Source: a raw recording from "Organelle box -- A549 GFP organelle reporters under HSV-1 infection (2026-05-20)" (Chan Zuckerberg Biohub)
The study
Live human lung adenocarcinoma A549 cells, each well carrying one of eight GFP-tagged organelle markers, were left uninfected or given mCherry-tagged herpes simplex virus 1 (HSV-1) at MOI 3 and imaged by spinning-disk confocal. For this marker there are 16 infected fields (well B4) and 9 uninfected fields (well A4); fields of one well may overlap and are not independent replicates.

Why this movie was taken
It is one infected field from this survey of organelles during infection, not chosen for what it shows. Top left: GFP-tagged VPS35 (retromer / endosomes), a maximum projection that may not span the cells' whole depth. Top right: label-free phase reconstructed from brightfield, one plane. Bottom left: the virus's mCherry, which fills infected cells, one plane. Bottom right: Hoechst (DNA), one plane. Eight frames, at 0, 3, 6, 9, 12, 15, 18 and 21 h after virus was added; 0.349 µm per pixel. Cells can move, divide or detach unseen between frames. Fluorescence is shown at gamma 0.7 with fixed contrast; the brightest parts can saturate. Bleaching, drift and focus are uncorrected.

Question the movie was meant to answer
Do the VPS35 signal, cell shape, nuclei and viral mCherry change over 21 h after virus is added, and if so when and in which cells?

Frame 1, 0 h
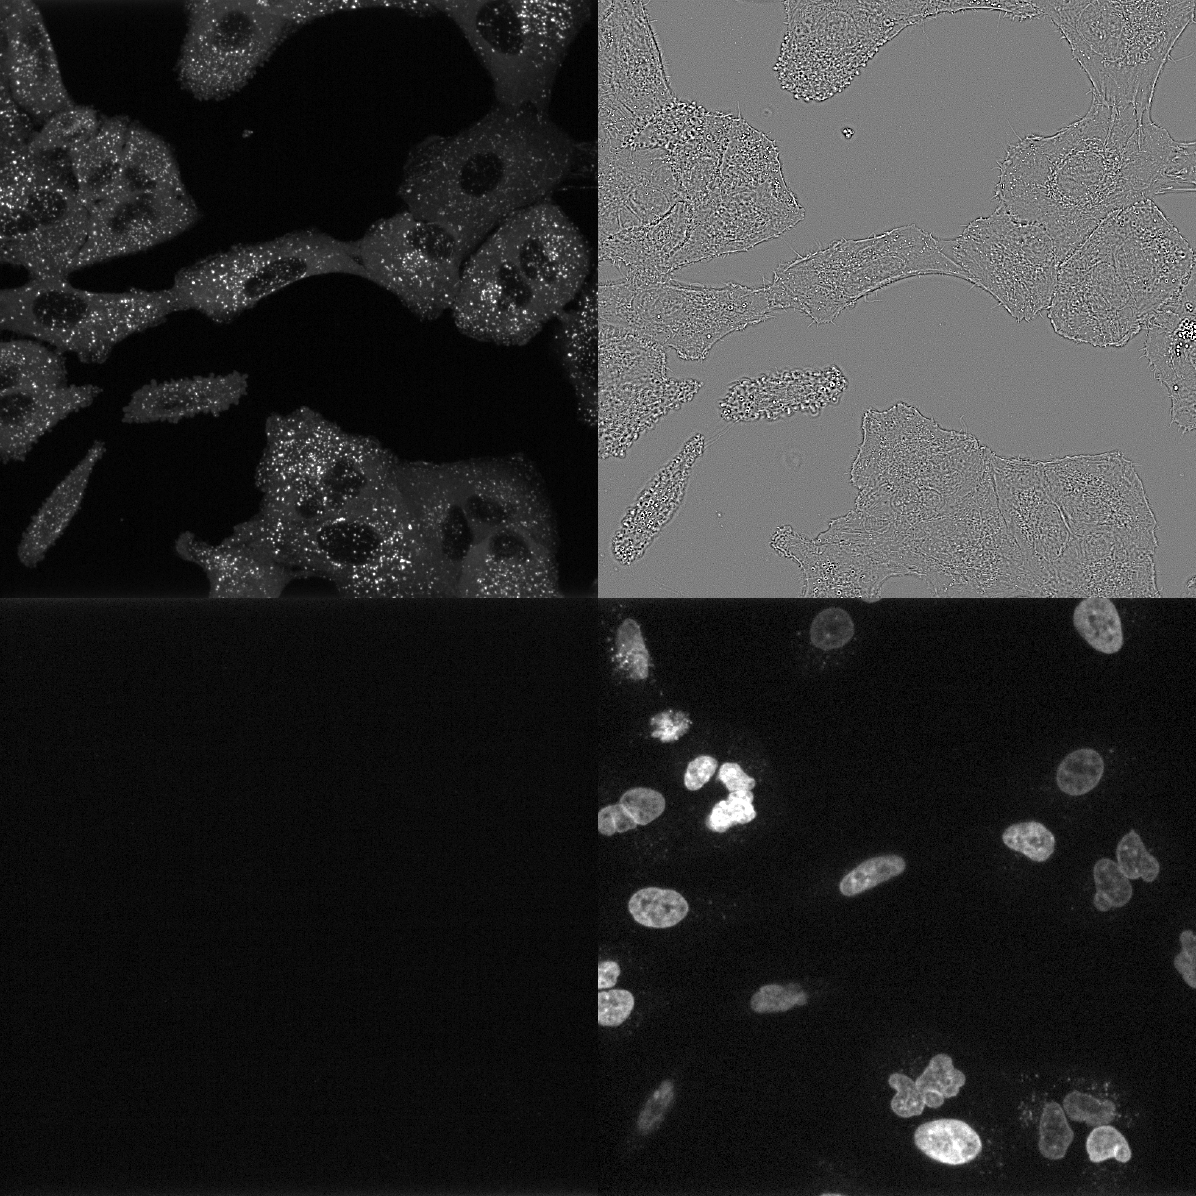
These A549 cells are running their normal endosomal sorting, with no sign yet of viral gene expression. VPS35 is the core scaffold of retromer, which cycles between the cytosol and endosome membranes, where, from other work, it collects receptors and other cargo and returns them to the Golgi or plasma membrane. Both pools are visible here: VPS35-GFP marks many bright puncta, probably endosomes, over a dimmer cytosolic haze that is excluded from nuclei. The haze and the number of puncta vary from cell to cell, so each cell is best compared with itself later.

Most cells are flat and well spread, joined in islands with open ground between them, though two isolated ones are narrow and granular. Hoechst shows interphase-like nuclei with textured chromatin, but several are lobed or clustered, and a few are very bright. These irregularities precede any viral effect, so they cannot later be credited to infection.

mCherry is at background everywhere, as expected before incoming genomes reach nuclei and are expressed; this does not show which cells have taken up virus. HSV-1 replicates DNA in the nucleus and is thought to acquire its final envelope from Golgi- and endosome-derived membranes, so the experiment asks whether retromer compartments, nuclei and cell shape change as mCherry appears.

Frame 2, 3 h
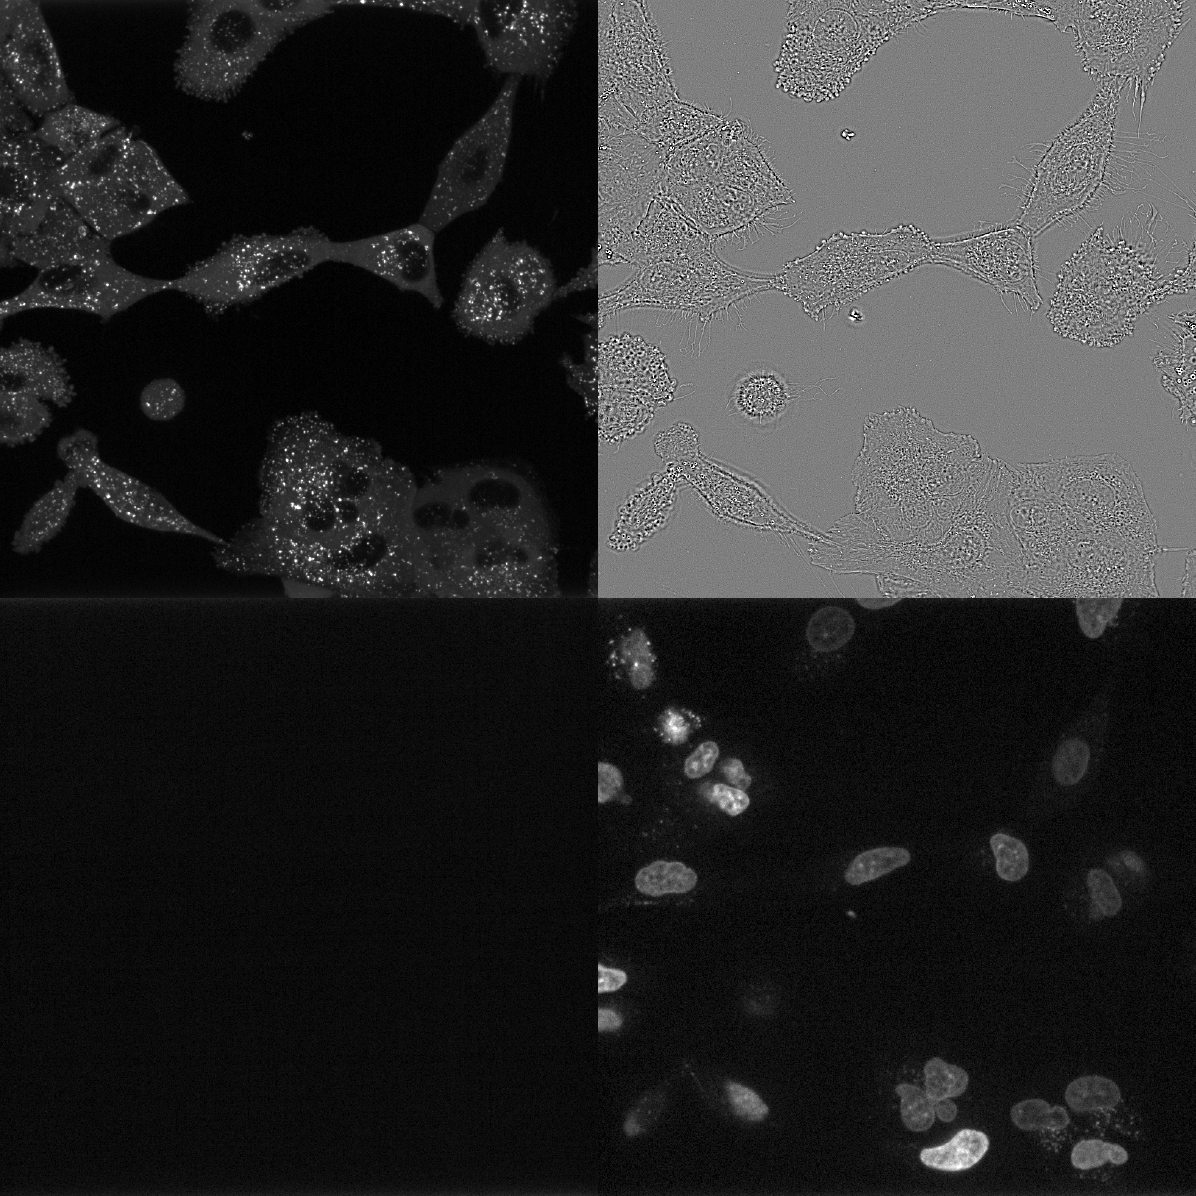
Several cells have pulled in their edges and loosened from their neighbours while viral mCherry is still at background. In the right-hand group, a broad, flat cell has become a spindle and its neighbour has narrowed, though VPS35 still shows them as two cells of different brightness. The binucleate cell beside them now stands apart. Fine fibres fringe the retracted edges in phase, probably retraction fibres still anchored where adhesions held. One isolated narrow cell has rounded up; its faint nucleus probably lies outside the Hoechst plane, so mitosis, detachment and early death cannot be separated.

In other work, HSV-1 begins immediate-early expression within hours, before a reporter need be detectable, and later makes cells contract. Cells here cover about a fifth less ground than at 0 h, whereas cells in uninfected fields have spread, so early infection fits better than ordinary motility. The controls sit in another well, so a handling difference is not excluded.

VPS35 still marks discrete puncta in most cells, so retromer remains on probable endosomes, with no shared redistribution. The rounded cell shows fewer distinct puncta, though rounding changes what the projection captures. Many nuclei have dimmer Hoechst but remain interphase-like; nuclei dim without virus too, so bleaching, dye loss or focus probably contributes.

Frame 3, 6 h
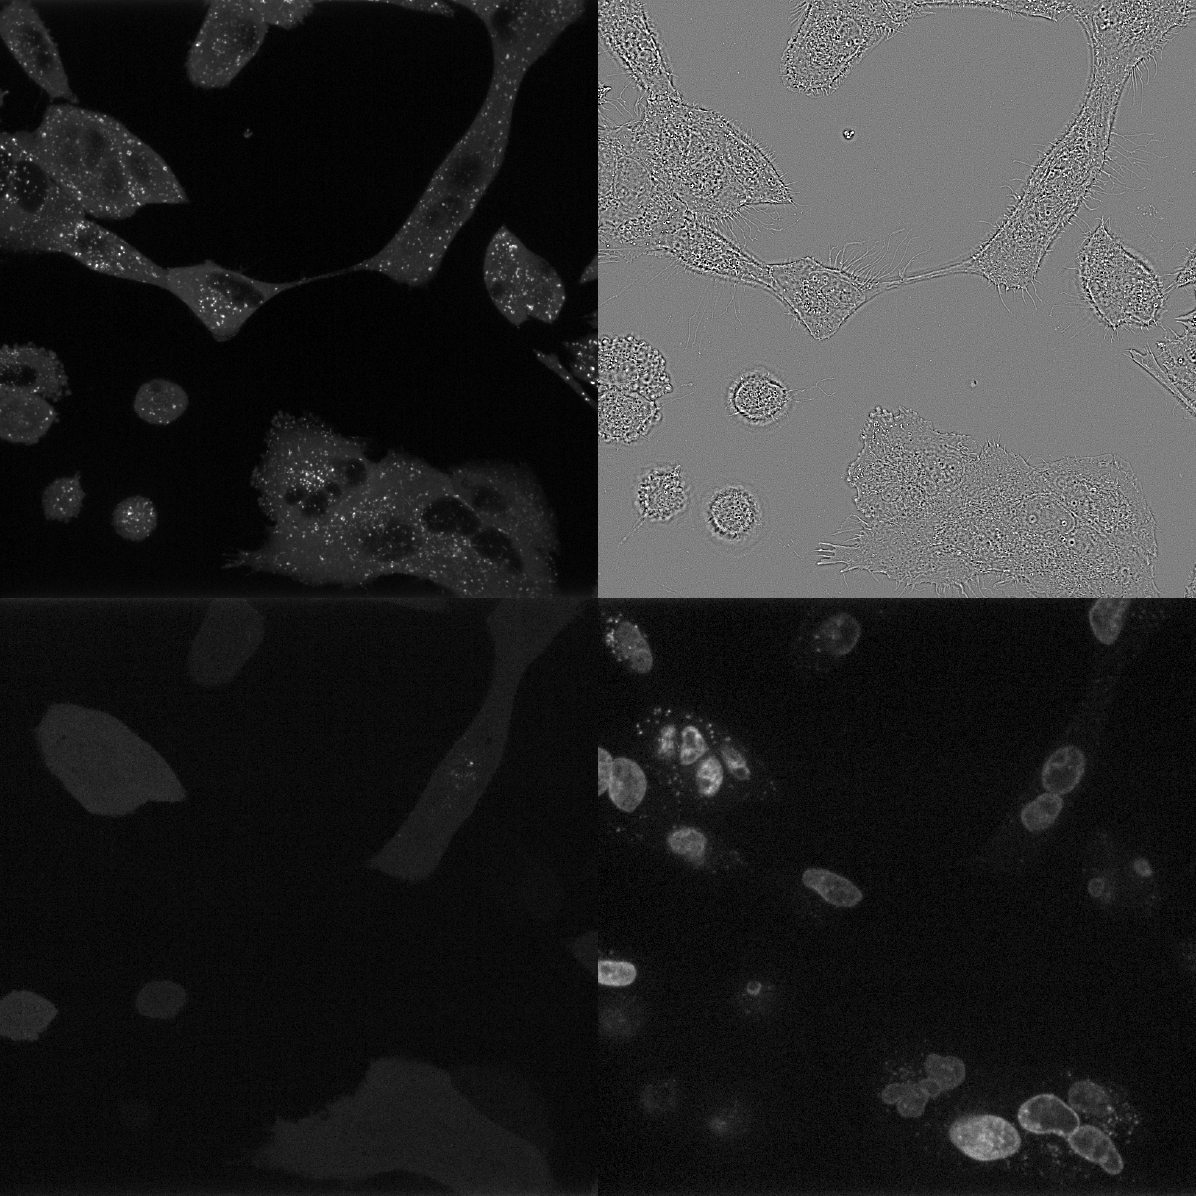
Some infected cells are now expressing viral genes. mCherry fills the upper-left cluster most strongly, and more weakly the right-hand strand, part of the lower island and several other cells. The cell that rounded by 3 h is positive and still round, which makes mitosis less likely.

Cells also appear to be fusing. The strand now has two abutting nuclei, probably those of the spindle and its narrowed neighbour, and its mCherry runs without a step toward a third nucleus in the cell above. In the lower island, one very bright nucleus and two dimmer ones, separated at 3 h by a VPS35 border, share continuous VPS35 haze and mCherry. In other work, HSV-1 glycoproteins can drive fusion; unseen movement or overlap could still mislead across a 3 h gap. mCherry is also even across four upper-left nuclei, but similar expression in neighbours would look the same.

Several nuclei in positive areas have rim-bright Hoechst and darker interiors, consistent with replication compartments pushing chromatin outward [PMC6832731], though a single plane cannot settle this.

VPS35 puncta are sparser in the upper-left positive cluster, while the mCherry-negative bridging cell keeps bright ones. Retromer may be leaving endosomes, but puncta also dimmed in a mCherry-negative island cell, and fusion would mix contents. The two narrow cells at lower left have rounded with little mCherry, so contraction does not track expression strictly.

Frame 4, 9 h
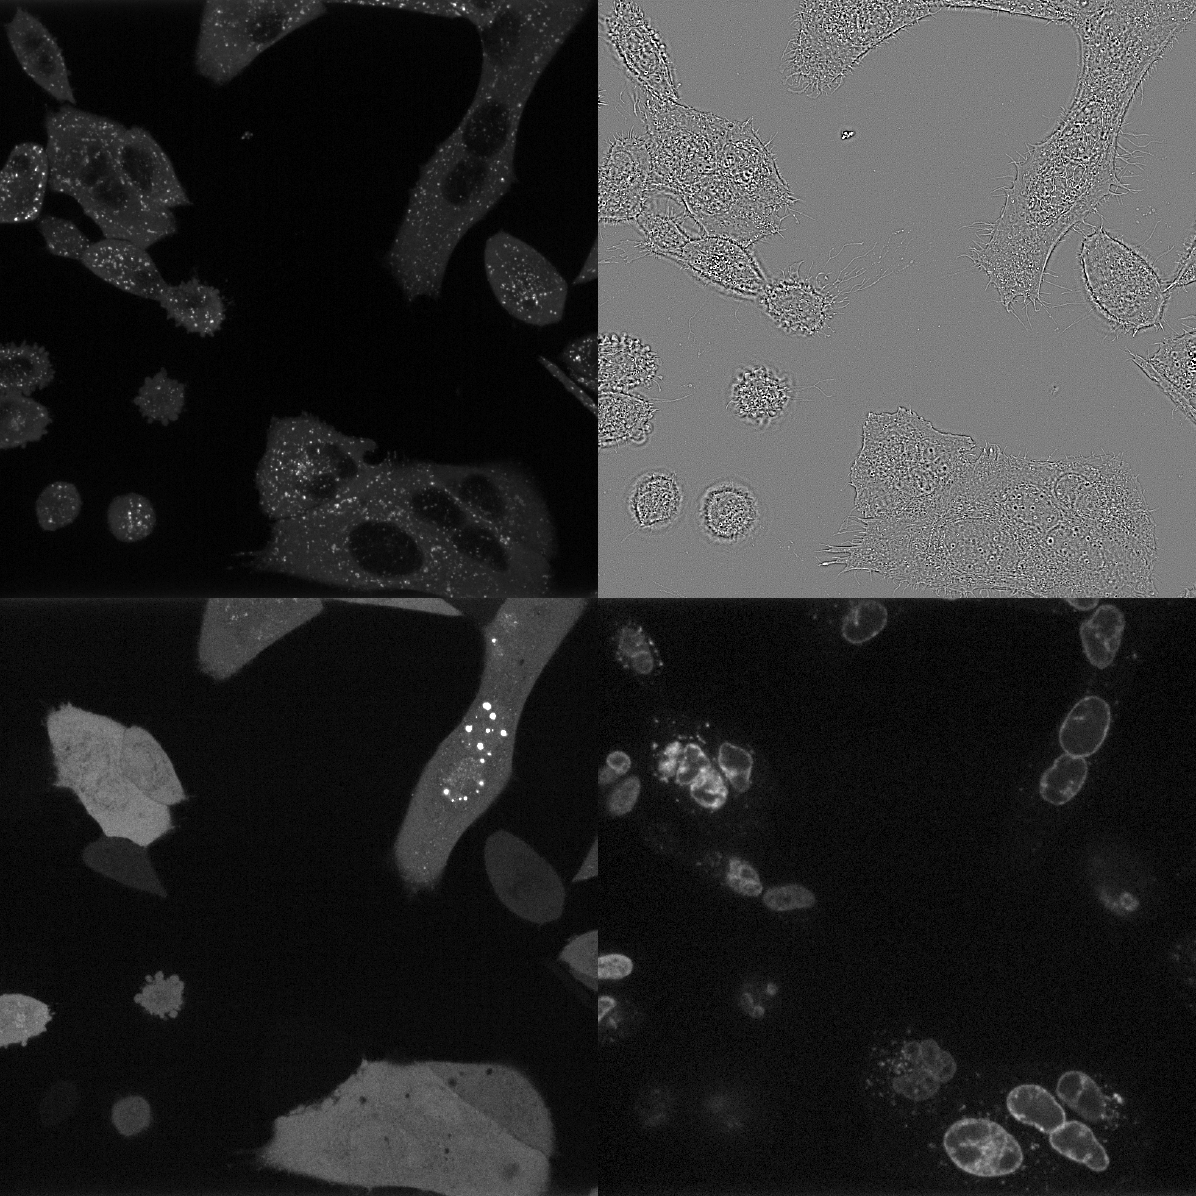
Viral gene expression has intensified and spread. mCherry rises sharply in cells already positive and appears in new ones, while one lower-island cell and the former bridging cell stay near background. The oval cell beside the strand, barely detectable at 6 h, is now clearly positive. Differences in virus uptake or genome activation could cause this staggering.

Sharp mCherry steps now divide the upper-left cluster, and separate the lower island's main cell from its right-hand neighbour. Unequal reporter pools imply intact membranes there. No step divides the strand or the three nuclei of the island's main cell, which supports fusion in both.

Nuclei in the strand and lower island have enlarged; the strand's lower pair covers about half as much area again as at 6 h. Hoechst concentrates at the rim, strengthening the case for replication compartments displacing chromatin. Bright mCherry bodies, mostly 1–3 µm across, have grown in the strand. About nine-tenths of their area lies within the Hoechst outlines, which favours viral assemblies or reporter aggregates in the nuclei, although one plane cannot exclude bodies just above or below.

The bridging cell has lost its tether and rounded despite little mCherry, whereas the positive rounded cell blebs, suggesting cortical contraction or injury. VPS35 puncta persist in many positive cells, arguing against wholesale retromer release from endosomes.

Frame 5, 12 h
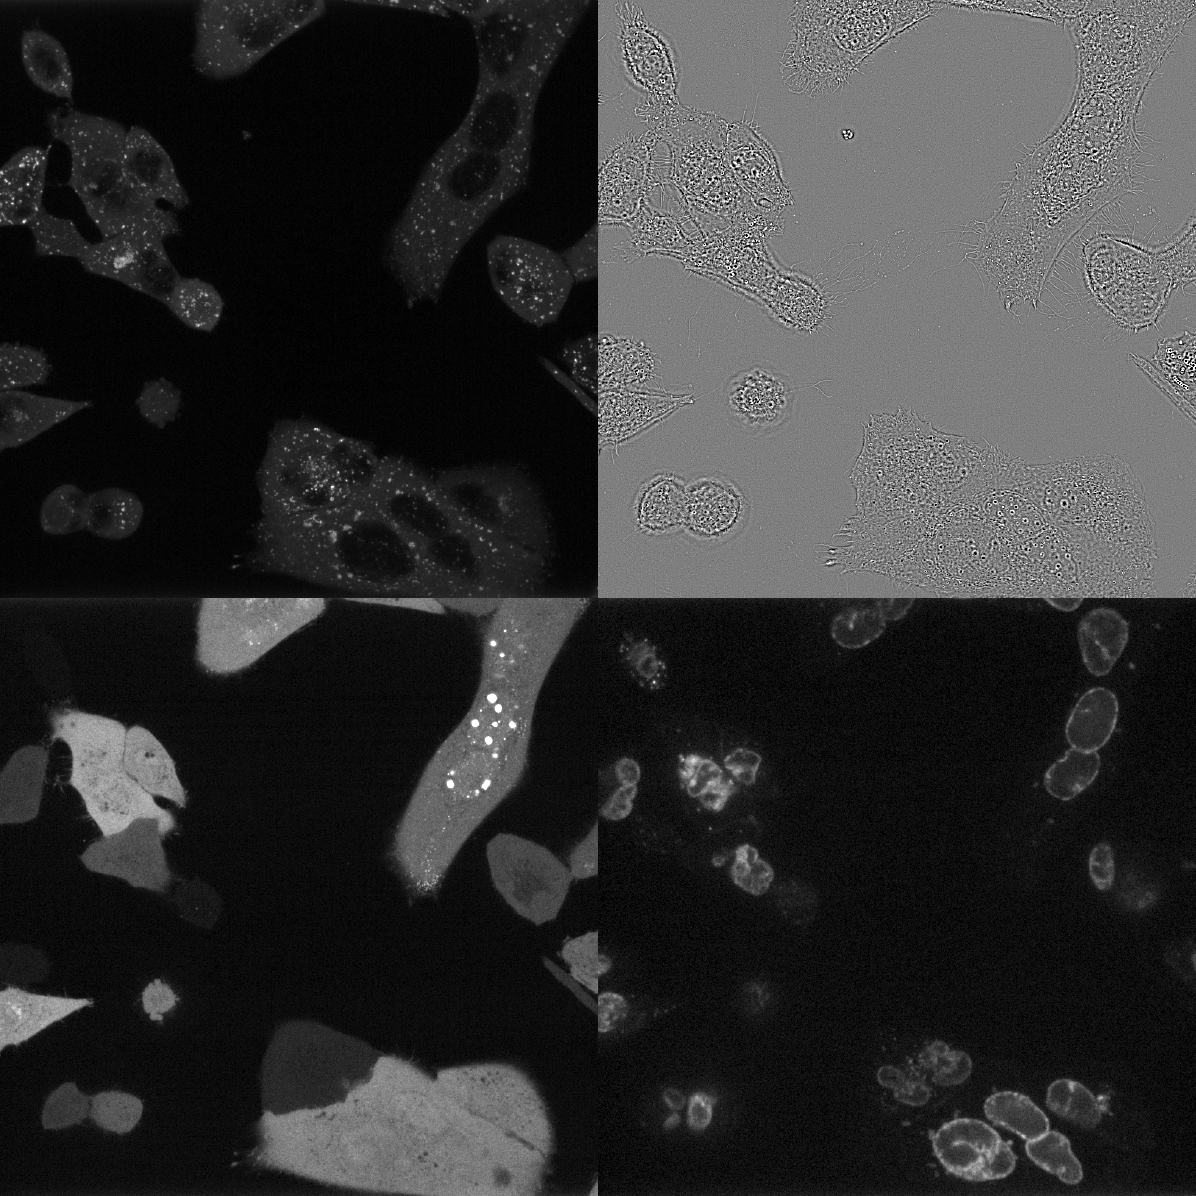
Viral gene expression is now reaching the late cells. The previously dark lower-island cell and the left-edge cell have become mCherry-positive, the bridging cell is just above background, and earlier positives have brightened. This favours staggered onset over resistance, although spread from neighbours is possible by now.

Two lower-island cells that differed in mCherry at 9 h now nearly match, and their border shows only in part. Partial fusion could have mixed their contents, but so could the dimmer cell catching up. The step to the newly positive cell stays sharp.

Contraction is not one-way: a strongly positive, blebbing cell at the left edge has re-spread into a point, while gaps open around the upper-left cluster.

VPS35 puncta have become faint in that high-mCherry cluster, yet a bright clump forms beside the nucleus of the dimmer cell below. Retromer endosomes may be dispersing or gathering at different infection stages. Rim-bright nuclei persist in the strand and lower island. Fine mCherry puncta collect at the strand's tip, perhaps viral assemblies or vesicles carried outward.

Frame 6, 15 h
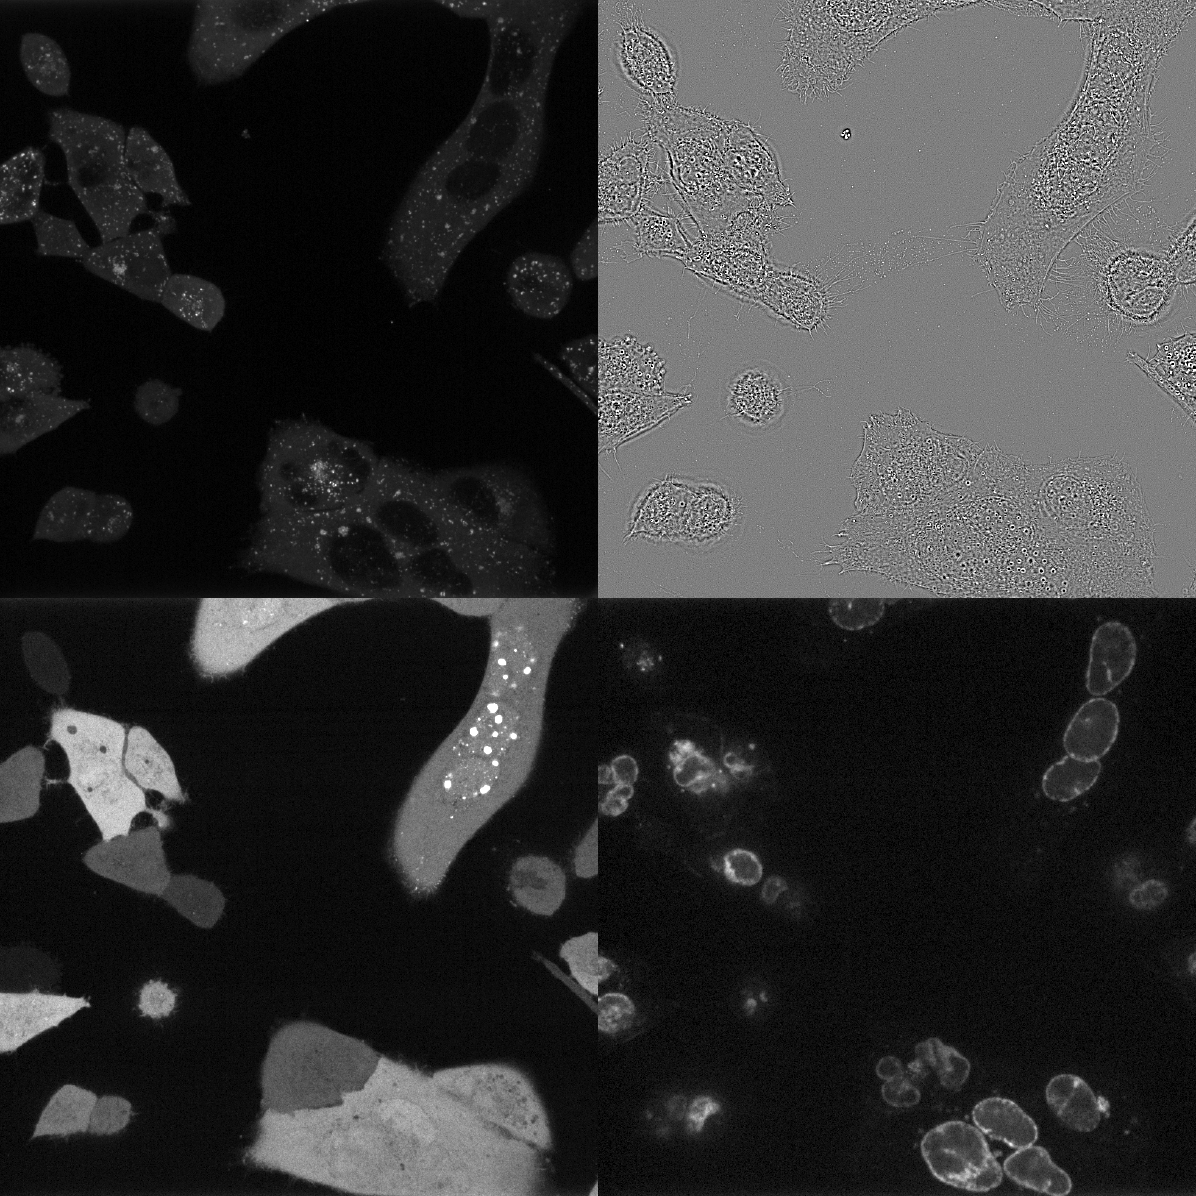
The later-infected cells are now following the early ones. mCherry has risen in the former bridging cell and the late lower-island cell, and the narrow upper-left cell is weakly positive. Below the upper-left cluster, the dimmer cell's irregular nucleus now looks round and rim-bright, consistent with chromatin displacement after viral expression, though focus could contribute. The same nucleus has lost most of its VPS35 shadow: signal over it rises while the surrounding haze falls. GFP-tagged protein may be entering a leakier nucleus, although cytoplasm above or below could mask the shadow in the projection.

In the lower island, the border between the two bright cells is now clearer, so their matching mCherry at 12 h more likely reflected catching up than fusion. The strand's three nuclei now sit almost end to end in the mCherry they have shared without a visible border since 6 h, which fits a syncytium; its tip puncta have largely gone.

The oval cell has rounded, leaving retraction fibres, while the lower-left pair has partly re-spread. The blebbing round cell keeps its mCherry, arguing against gross membrane rupture.

VPS35 puncta gather between the late island cell's nuclear lobes, perhaps as endosomes move along microtubules; the clump noted at 12 h is smaller but still there. Retromer clustering is therefore local to some cells and can last for hours.

